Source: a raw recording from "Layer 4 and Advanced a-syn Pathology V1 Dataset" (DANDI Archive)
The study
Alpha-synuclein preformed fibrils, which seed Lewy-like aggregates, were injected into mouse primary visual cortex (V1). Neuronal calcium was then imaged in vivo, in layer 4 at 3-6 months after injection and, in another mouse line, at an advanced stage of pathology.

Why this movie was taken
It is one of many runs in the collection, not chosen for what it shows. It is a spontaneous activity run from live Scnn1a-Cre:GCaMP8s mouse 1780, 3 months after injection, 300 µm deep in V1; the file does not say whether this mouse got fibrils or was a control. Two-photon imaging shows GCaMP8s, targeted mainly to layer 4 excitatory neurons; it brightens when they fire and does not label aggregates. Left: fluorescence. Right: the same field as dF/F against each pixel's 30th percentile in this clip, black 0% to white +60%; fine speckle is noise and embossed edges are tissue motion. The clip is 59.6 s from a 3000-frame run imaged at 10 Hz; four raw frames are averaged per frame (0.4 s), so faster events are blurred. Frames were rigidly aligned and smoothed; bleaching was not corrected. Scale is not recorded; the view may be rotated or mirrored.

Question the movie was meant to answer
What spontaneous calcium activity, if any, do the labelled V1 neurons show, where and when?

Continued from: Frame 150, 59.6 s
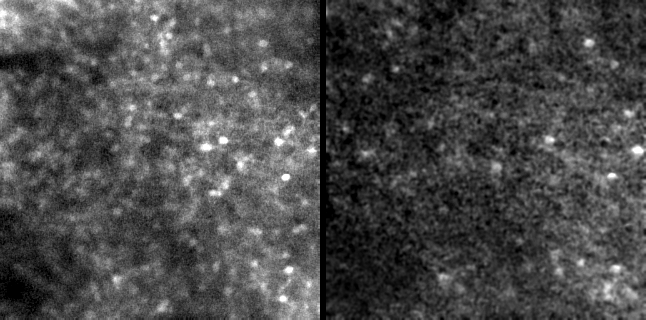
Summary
Layer 4 excitatory neurons receive thalamic visual input and excite one another. When they spike, calcium enters, GCaMP8s brightens, then dims as calcium is cleared. Throughout this clip, small, changing sets of neurons took staggered turns while most neighbours stayed near baseline. About a dozen were lit at 0 s, with two left-side cells strong to 1.6 s; an upper-right neuron and central cells followed (0.8-3.6 s), then an upper-edge pair (5.6-6.8 s) and a lower-right pair (9.2-9.6 s). Upper-left neurons held signal around 14.4-18 s, an upper-edge neuron fired at 18.8-20.4 s and again at 23.6 s, and marginal cells led from 26 to 31 s. Two separated neurons flashed together at 36.8 s. The strongest burst came from a right-of-centre neuron, rising from 46.4 s and strong to 52.0 s, with dendrite-like processes lit at 47.2 s. Several right-side neurons joined nearly together at 55.2-56.0 s, and a right-edge neuron was firing as the clip ended. Meanwhile, diffuse signal rose and collapsed across the field within a second, with deep lulls near 7.2, 15.6, 20.4, 28.4 and 32.0 s. In these lulls the tissue between cells dimmed by 12-21%, while steadily bright somata kept 90-100% of their contrast, so changing neuropil or out-of-focus activity is the likelier main cause, with smaller contributions from motion.

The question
The movie answers this largely. Labelled neurons do show spontaneous calcium activity: sparse, scattered transients lasting from under a second to several seconds. The best evidence is compact somata that brighten in both views or outlast a dark background: the lower-right neuron at 9.2-9.6 s, the upper-edge neuron at 23.6-24.0 s, the two neurons at 36.8 s, the top-border neuron at 39.2-41.2 s, the right-of-centre neuron at 46.8-52.0 s and the right-side recruitment at 55.2-56.0 s. Activity appears across the field, with repeated firing on the right in the second half. The somata do not fire as one population, but the diffuse signal around them rises and falls together across the field, probably as neuropil activity. Spike counts, and any effect of fibrils, cannot be judged.

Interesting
First, the right-of-centre neuron's thin, beaded processes lit at 47.2 s and were dark by 47.6 s while its soma stayed bright. Back-propagating spikes may have loaded dendrites that clear calcium faster. I am moderately confident; faster imaging over several planes would exclude a focus shift.

Second, some neurons switched on together within one or two 0.4 s frames: two separated cells at 36.8 s, a right-edge pair at 49.6 s, and lower-right neurons with a central soma at 55.6-56.0 s. They may share thalamic or local input, but confidence is low with so few events. Correlations across all 3000 frames, compared with time-shuffled traces, would test this.

Third, diffuse signal swung repeatedly, at first every 2-3 s, without a fixed direction. In layer 2/3 of mouse V1, neuropil fluctuations are coherent over at least 200 µm and depend on brain state (PMC5519560), so a shared network or arousal fluctuation is plausible here. Focus did shift slightly around 35.6-38.0 s, when somata lost about a tenth of their contrast with little change in diffuse signal, but the lulls show the opposite pattern. Recording pupil and running, with a calcium-insensitive second fluorophore, would separate neural activity from the remaining motion.

